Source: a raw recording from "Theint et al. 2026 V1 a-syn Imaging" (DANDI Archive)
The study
Lewy body dementias involve alpha-synuclein aggregates in cortical neurons and impaired visual perception. The authors inject primary visual cortex (V1) of Thy1-jRGECO1a mice with alpha-synuclein pre-formed fibrils, which seed aggregates, or a control solution, then image neurons through a cranial window over the following months, with and without visual stimuli.

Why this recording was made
It is one of many two-photon recordings, not selected for what it shows. Mouse 904, awake and head-fixed, faces a black screen 1 month after injection; fibril or control is not stated. The field is in upper layers of V1. jRGECO1a brightens in neurons and their processes when they fire; it does not report aggregates. Left: fluorescence. Right: same field, dF/F against each pixel's 30th percentile in the clip, 0% black to +111% white, smoothed; its faint flickering grain is photon noise. Pixels are 1.1 µm. The clip lasts 59.6 s, 150 frames about 0.4 s apart, each averaging 4 raw frames (10 Hz), so fast events are blurred. Frames are rigidly aligned; motion in depth remains and bleaching is uncorrected. No stimulus is presented.

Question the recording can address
Which cells, if any, change brightness without visual stimulation, when, and how are they distributed in the field?

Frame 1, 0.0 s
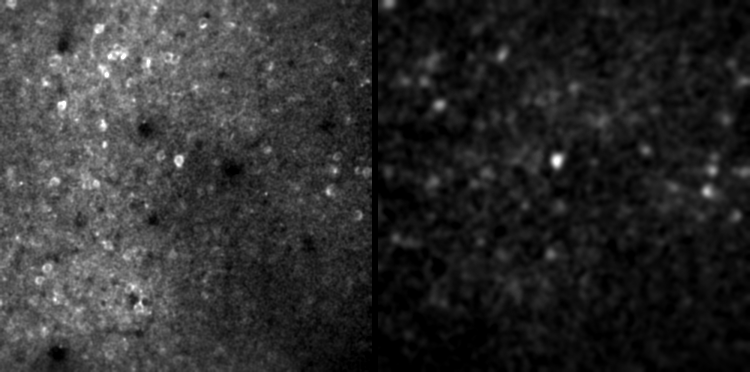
This is upper-layer V1 in an awake mouse, where neurons, probably mostly layer 2/3 pyramidal cells given the Thy1 promoter, keep exchanging recurrent and long-range input even without a visual stimulus. When a neuron spikes, voltage-gated channels admit calcium, which binds jRGECO1a's calmodulin domain and brightens the sensor. The calcium clears more slowly than the spike, so each burst leaves a longer trace. Many somata appear as rings because an export signal keeps the sensor out of the nucleus; the haze between them is neuropil, and the round dark gaps are probably blood vessels crossing the plane.

In other work, alpha-synuclein fibrils template the neuron's own, largely presynaptic, protein into aggregates, which could alter transmission and excitability. This clip can show which cells fire spontaneously, but not whether aggregates are present, and the treatment is unknown.

At the start, activity is sparse. One soma between the two central vessels is far above its own low level, consistent with recent or ongoing spiking. A few scattered cells are moderately raised, including one in the upper left and a loose group toward the right edge, while most somata stay near baseline and the neuropil is only slightly raised. Bright resting fluorescence is a poor guide to firing: many bright rings show little dF/F. They may express more sensor, and jRGECO1a is known to accumulate in lysosomes in these mice, which adds unresponsive background (PMC6181368).

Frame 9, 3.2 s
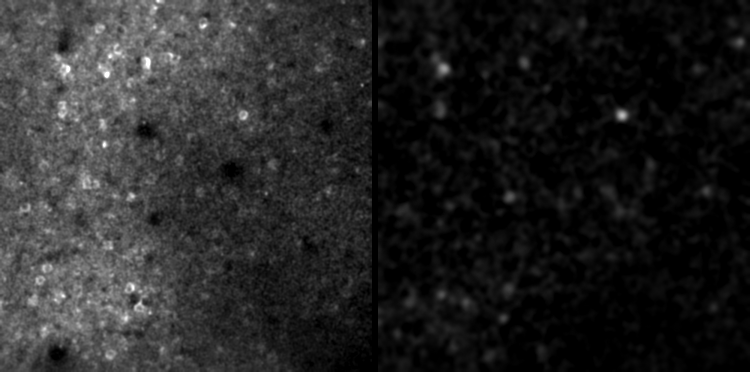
Spontaneous firing passes from one scattered neuron to another rather than recruiting the whole field. The central soma fades within about a second, then is modestly raised again at 2.4 s. A close neighbour brightens by 0.8 s, peaks at 1.2 s and then falls too; two nearby cells active in succession need not be connected.

The strongest event is in a lower-left soma beside a probable vessel. At baseline at 0.4 s, it exceeds the display ceiling from 1.2 to 2.0 s, keeps roughly half its signal at 2.8 s and is nearly gone by 3.2 s. In V1 of other Thy1-jRGECO1a mice the signal halves within 0.11–0.18 s of the last response peak (PMC6181368), so this neuron probably kept spiking for well over a second. Surrounding cells stay quiet, which argues against motion in depth.

A soma right of centre is moderately raised at 0.4–1.2 s and again at 2.8 s, suggesting repeated firing. By 3.2 s a different upper-right soma and one in the upper left have risen. The neuropil does not rise when the lower-left burst starts; it brightens by some 14–20% across the field only at 2.4 s, for about one frame, while that cell is fading. The bursts therefore look sparse and poorly synchronised.

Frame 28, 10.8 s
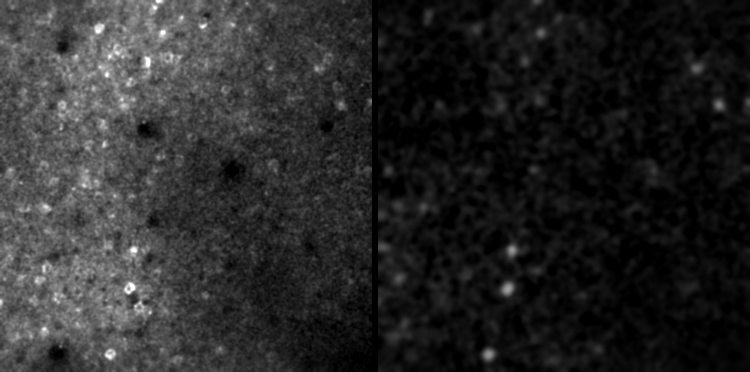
Spontaneous firing keeps turning over among scattered neurons, with a near-silent moment between. The upper-left soma active at 3.2 s is near baseline by 4.4 s. Another upper-left soma fires at 4.8 s and is joined by a neighbour by 5.6 s, when the upper-right soma also rises again, consistent with separate bursts.

At 6.8–7.2 s almost every soma and the neuropil sit at or below baseline. Shared synaptic drive may have lapsed briefly, as happens when cortical state changes in other work. Resting rings keep their usual contrast, so motion in depth is a poor explanation, but a dip in illumination could look the same.

Activity then returns in different cells: two adjacent somata left of the central vessel at 8.0–8.4 s, and a lower-left one at 9.2 s. The strongest event comes at 10.0 s, when a soma right of the central vessel nears the display ceiling, with two others and slightly raised neuropil, and is gone one frame later. Three lower-left somata plus two at upper right are active by 10.8 s. Neighbours rising together may share input, but sampling is too slow to establish coupling.

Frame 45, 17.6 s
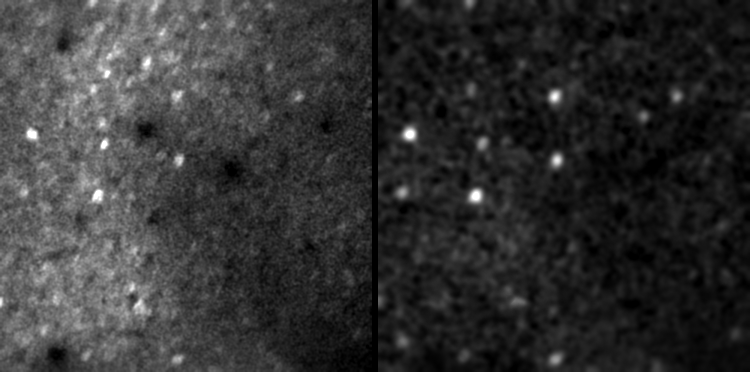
Spontaneous firing gathers into a joint burst, thins to single cells, lapses, then returns strongly, probably with the animal moving. At 11.2–11.6 s about ten scattered somata are active at once, among them one at the top edge, a pair at upper right and two at lower left. A second soma near the top edge stays bright to 12.4 s and an upper-left one beside a vessel follows at 13.2 s. At 13.6 s a left-edge soma reaches the display ceiling alone, against a quiet field, and has dropped to about a third by 14.0 s. By 14.4 s almost all cells and neuropil are near or below baseline with rings still sharp, so defocus is a poor explanation for this lull.

The left-edge soma rises again at 14.8 s, dips, and stays at the ceiling from 15.6 to 17.6 s. Such a long plateau points to sustained spiking. The soma between the central vessels is bright at 14.8–15.2 s, declines over the next two frames and returns at 17.2–17.6 s, when several others and the neuropil are also raised.

Rings smear from 14.8 s, most at 15.2 and 17.2–17.6 s and mostly along one direction, which indicates sideways tissue movement within a frame; a depth change may accompany it. Cells bright only then, such as one above the central vessels, are less certain. In other work, locomotion engages fewer excitatory V1 neurons in darkness than during visual stimulation, 28% against 47% (PMC5030095), so movement need not explain the firing.

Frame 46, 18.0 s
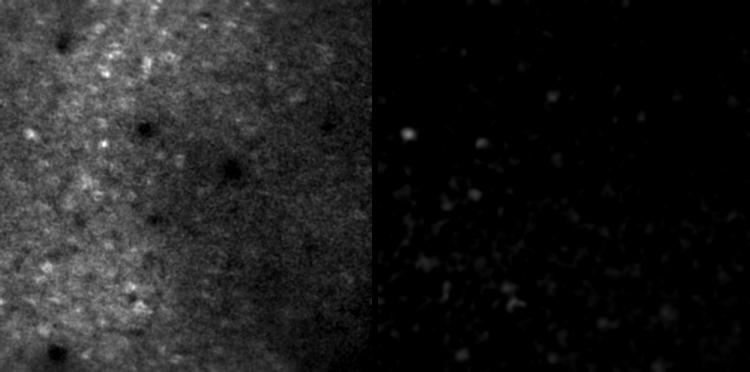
The burst of activity collapses within one 0.4 s step, probably because most of the active neurons stop firing together. The left-edge neuron, at the display ceiling at 17.6 s, keeps roughly half its signal, and a soma to its right also stays modestly raised.

Other cells fall much further: the somata above and between the central vessels, and one left of centre that had been at the ceiling, are now faint. In Thy1-jRGECO1a mice the signal halves in under 0.2 s (PMC6181368), so calcium clearance alone can take a soma this low if its spiking ended during the previous frame, and the left-edge cell may simply have stopped later or kept firing a little.

The neuropil drops to or below baseline across the whole field at the same moment, which could mean a withdrawal of shared drive. Resting rings are still softened, though somewhat clearer than at 17.6 s, so the tissue has probably not settled and movement may contribute to both the rise and the loss. The left-edge cell remains the best-supported responder.

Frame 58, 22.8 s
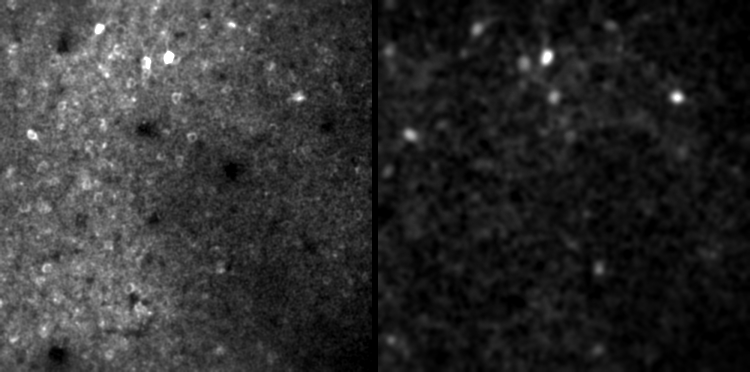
Spontaneous firing resumes as repeated bursts in a few neurons, separated by a near-silent moment. The soma between the central vessels is faint at 18.8 s, already strong at 19.2 s and highest at 19.6 s. It falls to about half by 20.4 s, rebounds at 20.8 s, is still bright at 21.2 s and is weak by 21.6 s. Rings soften a little around 19.6–20.0 s but are clear from 20.4 s, so the rebound is best explained by renewed spiking, and this cell's earlier rise at 17.6 s may also have been partly real.

The left-edge neuron fires alongside it at 19.2–19.6 s. An upper-right soma and one above the central vessels brighten only around 20.4–20.8 s. After a lull from 21.6 to 22.4 s, when neuropil falls below baseline, a different set rises together by 22.8 s: an upper soma at the ceiling, its dimmer neighbour, one far to the right near the ceiling, and others at upper left. The left-edge neuron returns too.

Neuropil is slightly raised at 19.6, 21.2 and 22.8 s, which could reflect shared input or fluctuating illumination. A uniform brightness shift could not single out these somata.

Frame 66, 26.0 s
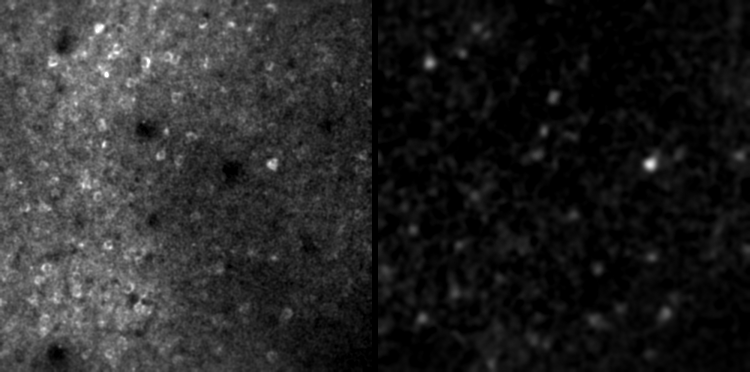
Spontaneous firing widens into a joint burst at 23.2 s, then moves through scattered neurons over about two seconds and thins out. At 23.2 s the neuropil is raised by nearly 20% and about nine somata are active from the left edge to the lower right. The upper soma at the ceiling at 22.8 s is still bright then and gone by 24.0 s, whereas its dimmer neighbour peaks only at 24.4–24.8 s. Their joint rise therefore did not mean they fired in step: any shared input seems to combine with each cell's own synaptic drive and threshold.

An upper-left soma holds the ceiling from 23.6 to 24.4 s, and one at the right edge joins it at 24.0 s as neuropil falls back. A soma just below the upper pair is bright at 23.2 s, near baseline at 24.0 s and bright again from 24.8 s with its peak at 25.2 s, which suggests two bursts.

Several upper-field cells and the neuropil rise together at 24.8–25.2 s, then mostly fade by 25.6 s, consistent with a brief shared drive. Resting rings stay fairly crisp, so defocus is a weaker explanation. At 26.0 s a soma right of the central vessel dominates, with weaker lower-right activity.

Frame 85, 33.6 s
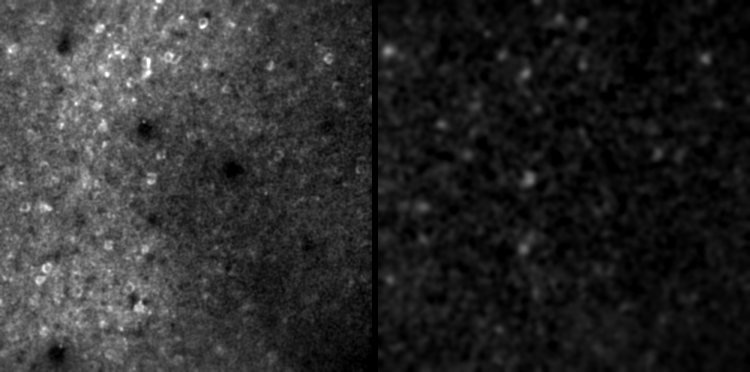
Spontaneous firing comes in two brief bursts, each after a near-silent moment, then thins out. The soma dominant at 26.0 s is near baseline by 27.2 s, when a right-edge soma and one below and right of the central vessel are modestly raised. Both fade by 28.4 s as neuropil drops. At 28.8 s the formerly dominant soma returns to the display ceiling, with a left-side and a far-right cell, against quiet neuropil; this looks like independent firing. One frame later almost everything is quiet.

At 29.6 s the field reactivates in more than ten cells, the broadest set so far. The right-edge soma and its partner below the vessel reach the ceiling together alongside a left-side soma. Rising together twice hints at shared drive for that pair, but their decays differ: the right-edge cell has fallen by more than half at 30.0 s, whereas its partner is still at the ceiling and bright at 30.4 s.

At 29.6 s thin curved processes also appear, one near the lower active soma, and others at lower left. These are probably dendrites filling with calcium, perhaps as spikes propagate back into them. Resting rings stay sharp, so a depth shift is a weaker explanation.

By 31.2 s the three strongest cells have faded and other left-side somata are active. After another lull at 32.0–32.4 s, with one upper-left soma bright into 32.8 s, only modest, scattered activity returns at 33.6 s.

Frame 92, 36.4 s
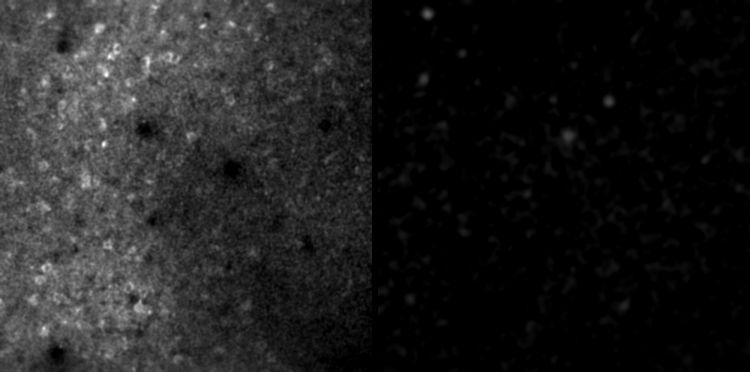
Spontaneous firing stays sparse and weaker than at 29.6 s, passing between small sets of neurons before subsiding. The modest activity of 33.6 s has mostly faded by 34.0 s, when a soma near the bottom edge rises within a diffuse patch. That patch lingers at 34.4 s and may be local neuropil or a cell just out of focus. Two upper somata are then active, but gone by 35.2 s.

At 35.2 s several left-side somata and a pair near the central vessels rise with slightly raised neuropil, consistent with weak shared drive. Their timing then diverges: the left-edge neuron seen bursting earlier peaks at 35.6 s and is nearly gone by 36.0 s, probably a brief burst, while a top-left soma stays raised from 35.6 to 36.4 s.

The lower cell of the central pair fades at 35.6 s and returns weakly at 36.4 s. By then the neuropil is at baseline and almost every other cell is silent. Resting rings keep their usual contrast through 36.4 s, so this lull looks like reduced drive rather than tissue movement.

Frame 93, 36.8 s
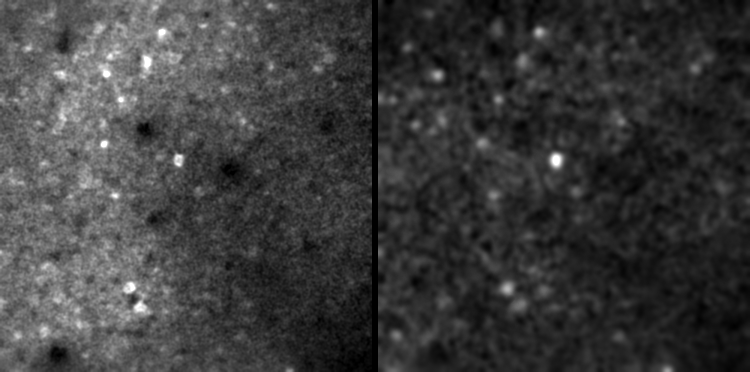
Several scattered neurons and the whole field brighten within one 0.4 s step, as the tissue moves and cortical drive perhaps rises with it. A soma between the two central vessels goes from no visible signal to the display ceiling. A lower-left soma beside a small vessel and several upper-left cells rise more modestly, while the top-left soma and the lower cell of the central pair, both raised at 36.4 s, fade.

Many resting rings lose their outlines or disappear, as at 17.6 s: they keep only about three-quarters of their usual contrast. The rise between somata is large, 21–26%, and almost equal across the field. Shared drive to the neuropil could do this, but so could a change of plane or illumination, and nothing here records the animal's behaviour. Quiet cells leaving the plane and others entering it could produce much of the exchange among weaker cells.

The soma between the vessels stands far above the neuropil rise and sits where a ring is visible in sharper frames, so spiking is likely there.

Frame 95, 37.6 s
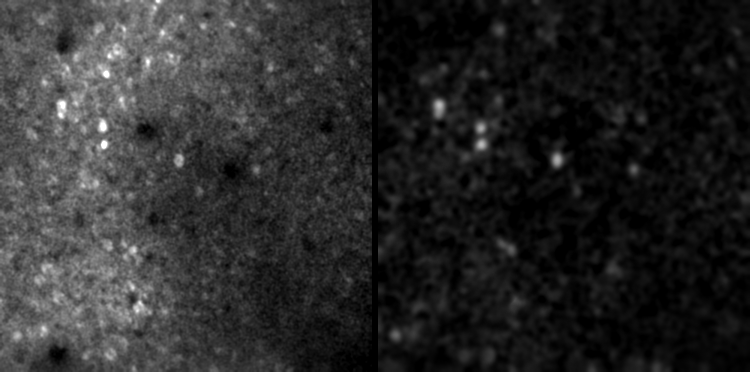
The soma between the central vessels now looks like a neuron that really fired, and kept firing. It is at the display ceiling at 36.8 s, still near it at 37.2 s, and clearly lower but well above baseline at 37.6 s, when resting rings have regained most of their contrast and neuropil has dropped. In Thy1-jRGECO1a mice the signal halves in under 0.2 s (PMC6181368), so clearance alone could not hold it near the ceiling for a whole further frame; continued spiking fits better, and better than a bright cell simply passing through focus.

Left of the upper central vessel, one soma peaks at 37.2 s and partly decays, while the cell just above it becomes clearly active only at 37.6 s. That second cell rises against falling neuropil, so local spiking is likely. The neighbours may share input, but the delay does not show that one drives the other. An upper-left soma stays raised in both frames.

Several others, including upper-right and upper-left somata, are raised at 37.2 s and gone by 37.6 s. Brief firing or the tissue returning toward its usual plane could explain these.

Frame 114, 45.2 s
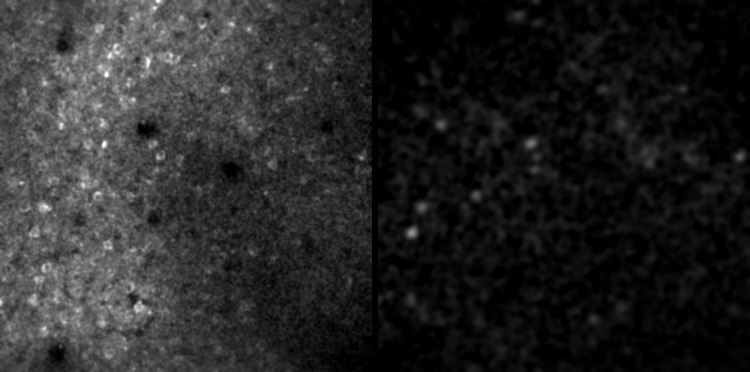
Spontaneous firing keeps passing between scattered neurons, but after one strong burst it weakens into a lull and a modest recovery. The soma between the central vessels rises again at 38.0 s before falling to a faint level by 38.8 s, so it fires repeatedly rather than merely decaying. An upper-right soma hits the ceiling at 38.4 s, and the central soma's left neighbour, inconspicuous at 37.6 s, becomes the brightest cell at 38.8 s. Neuropil is near baseline, so local spiking explains these successive peaks better than a field-wide brightness change.

All three are near baseline by 40.0 s, when other cells are moderately active. At 40.8 s a soma below and right of the central vessel fires, and at 41.2 s one above the central vessels reaches the ceiling as neuropil rises, more on the left than the right. By 41.6 s both are fading and an upper-left soma stands out.

Almost the whole field is quiet from 42.0 to 43.2 s. Resting rings remain distinct, so reduced shared drive is plausible, though dimmer illumination is not excluded. A lower-left soma rises at 44.0 s and fades as different left-side cells, one beside the upper central vessel and a right-edge soma become modestly active by 45.2 s.

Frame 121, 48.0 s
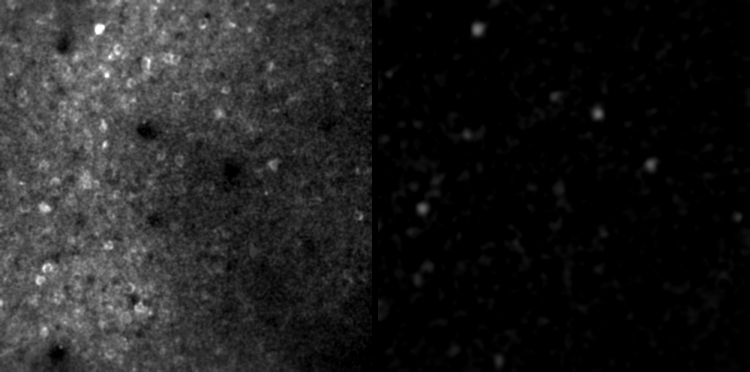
A few neurons fire a strong burst together, then stop at different times while the surrounding neuropil goes quiet. A left-side soma and one at upper left, beside a vessel, rise by 46.0 s and reach the display ceiling at 46.4 s, when a soma above the central vessels also peaks and the neuropil lifts slightly. A brief shared drive could explain the coincidence. At 46.8 s two more cells peak: a close neighbour of the left-side soma, and one right of the central vessels.

The soma above the vessels declines steadily and the upper-left one fluctuates, partly recovering at 47.2 s. The left-side cell stays at or near the ceiling through 47.6 s and halves by 48.0 s. In Thy1-jRGECO1a mice the signal halves in under 0.2 s (PMC6181368), so it must have kept spiking for more than a second, though clipping hides the true peak. Resting rings keep full contrast throughout, which favours spiking over depth motion.

By 47.6–48.0 s the neuropil is at or below baseline, yet the soma right of the central vessels stays modestly active and another, above them, appears at 48.0 s. Individual cells can therefore still fire when the population signal is low.

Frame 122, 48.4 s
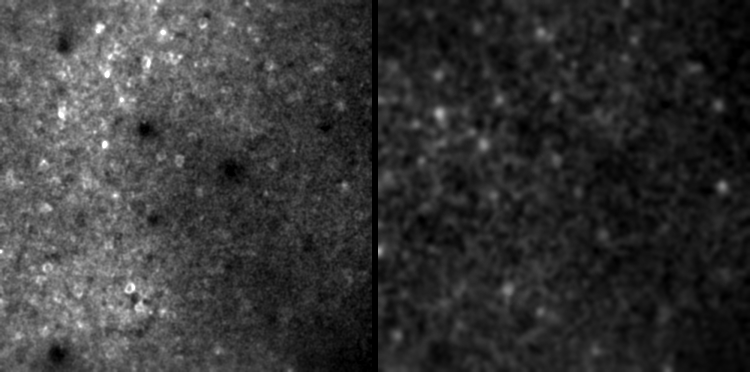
The population signal jumps within one 0.4 s step, probably through a rise in shared cortical drive, slight tissue movement or both. Neuropil that was at or below baseline at 48.0 s is now raised by about 17–22% in every part of the field, and the active set changes almost completely.

Resting rings lose only about a tenth of their contrast, far less than at 17.6 or 36.8 s, so movement is a weaker explanation this time, although a change in illumination could also lift the whole field. The somata right of and above the central vessels lose their dF/F and sink back to the faint outline they have at rest; calcium clearance after a brief burst is enough to explain that.

Newly bright cells at upper left, the left edge and far right could be firing or entering focus. A lower-left ring beside a small vessel, visible in both frames and now brighter, is a better candidate for spiking, though its rise is modest.

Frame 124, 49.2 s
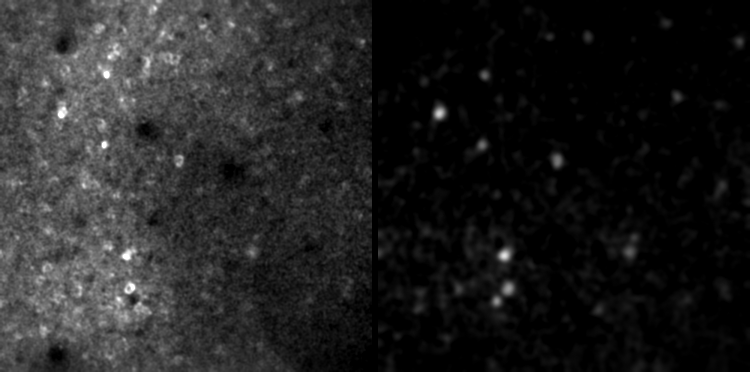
A few neurons fire a strong burst as the population-wide rise of 48.4 s ebbs. The upper-left soma, only moderately raised then, exceeds the display ceiling at 48.8 s and is still strong at 49.2 s, so it probably went on spiking. The soma between the central vessels, whose ring is visible throughout, also peaks at 48.8 s and halves by 49.2 s, as expected of spiking followed by calcium clearance. A faint streak below the upper-left soma is probably a proximal dendrite filling with calcium.

Neuropil falls in two steps to or near baseline, yet three lower-left somata near the small vessel strengthen at 49.2 s, which favours local spiking over a field-wide change. The lower-left ring flagged at 48.4 s dips first, so its activity at 49.2 s is the firmer evidence.

Upper-right and lower-right somata, sharp and bright at 48.8 s, lose more than half their signal in one step. That is close to what clearance alone would give with a sensor that halves in under 0.2 s (PMC6181368), so depth motion is not needed to explain it. The far-right signal also fades, leaving its origin uncertain.

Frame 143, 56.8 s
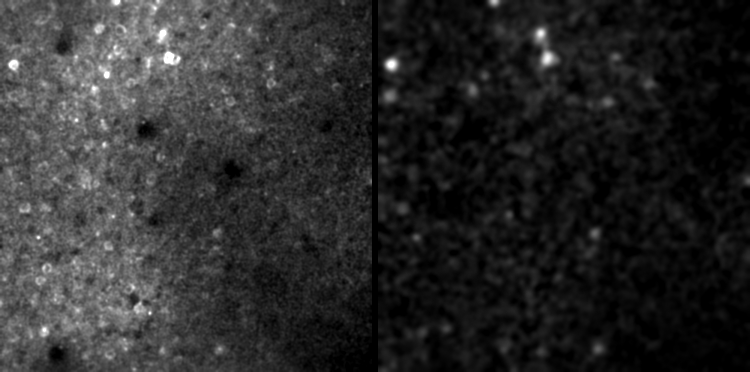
Spontaneous firing subsides, returns in a few neurons, lapses again and then rebounds as a joint burst in the upper field. The lower-left trio and the upper-left soma active at 49.2 s are near baseline by 50.4 s. An upper soma and one at the left edge brighten at 50.8 s and peak at 51.2 s. The soma between the central vessels, silent until then, jumps far past the display ceiling in that frame, is lower at 51.6 s and is still bright at 52.8 s. So slow a decline, in a sensor that halves in under 0.2 s (PMC6181368), means it kept spiking for over a second. Rings soften slightly at 52.0 s but are otherwise clear. A soma just above it peaks only at 52.8 s, as a few upper-right cells rise modestly; this staggered timing does not show a connection. Two lower-left cells follow at 53.2 s, and one at the top edge at 53.6 s.

At 54.4 and 55.6–56.4 s most cells and neuropil are at or below baseline, probably because shared drive has weakened.

By 56.8 s neuropil is raised broadly and several upper somata are strongly active. One was already a visible resting ring, which favours spiking. A bright cell at the left edge, above the neuron that burst there before, is nearly invisible at rest, but other rings keep their contrast, so firing is more likely than a change of focus.

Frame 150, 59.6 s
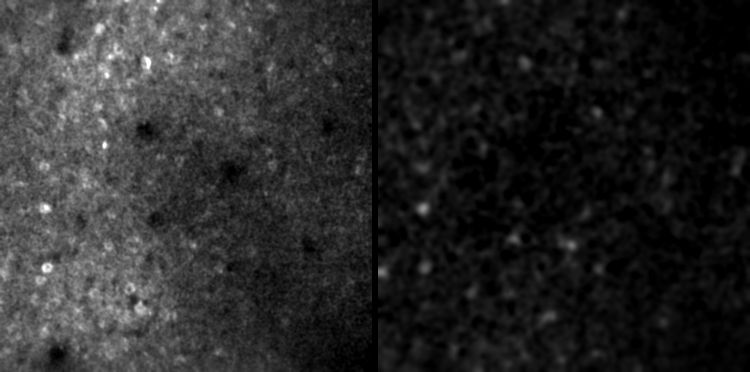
The joint burst in the upper field decays, and spontaneous firing then passes through a few scattered neurons to the end of the clip. The left-edge cell and the lower of the upper pair stay bright at 57.2 s, when resting rings are crisp, and are nearly gone by 57.6 s. Their persistence in a sharp frame supports firing rather than entry into focus.

With neuropil low, an upper-left soma beside a vessel brightens at 57.6 s, reaches the display ceiling at 58.0 s together with a left-side soma, and is fading by 58.4 s. Its lower neighbour and a soma between and above the central vessels, modest at 58.8 s, peak at 59.2 s. Against quiet neuropil, this favours local spiking.

By 59.6 s both have largely faded while left-side cells and neuropil rise modestly. Rings soften only slightly, so a small tissue movement may contribute.

Across the minute, firing was sparse and distributed, with intermittent joint bursts and lulls. Without the treatment or a comparison recording, nothing here can be attributed to alpha-synuclein.

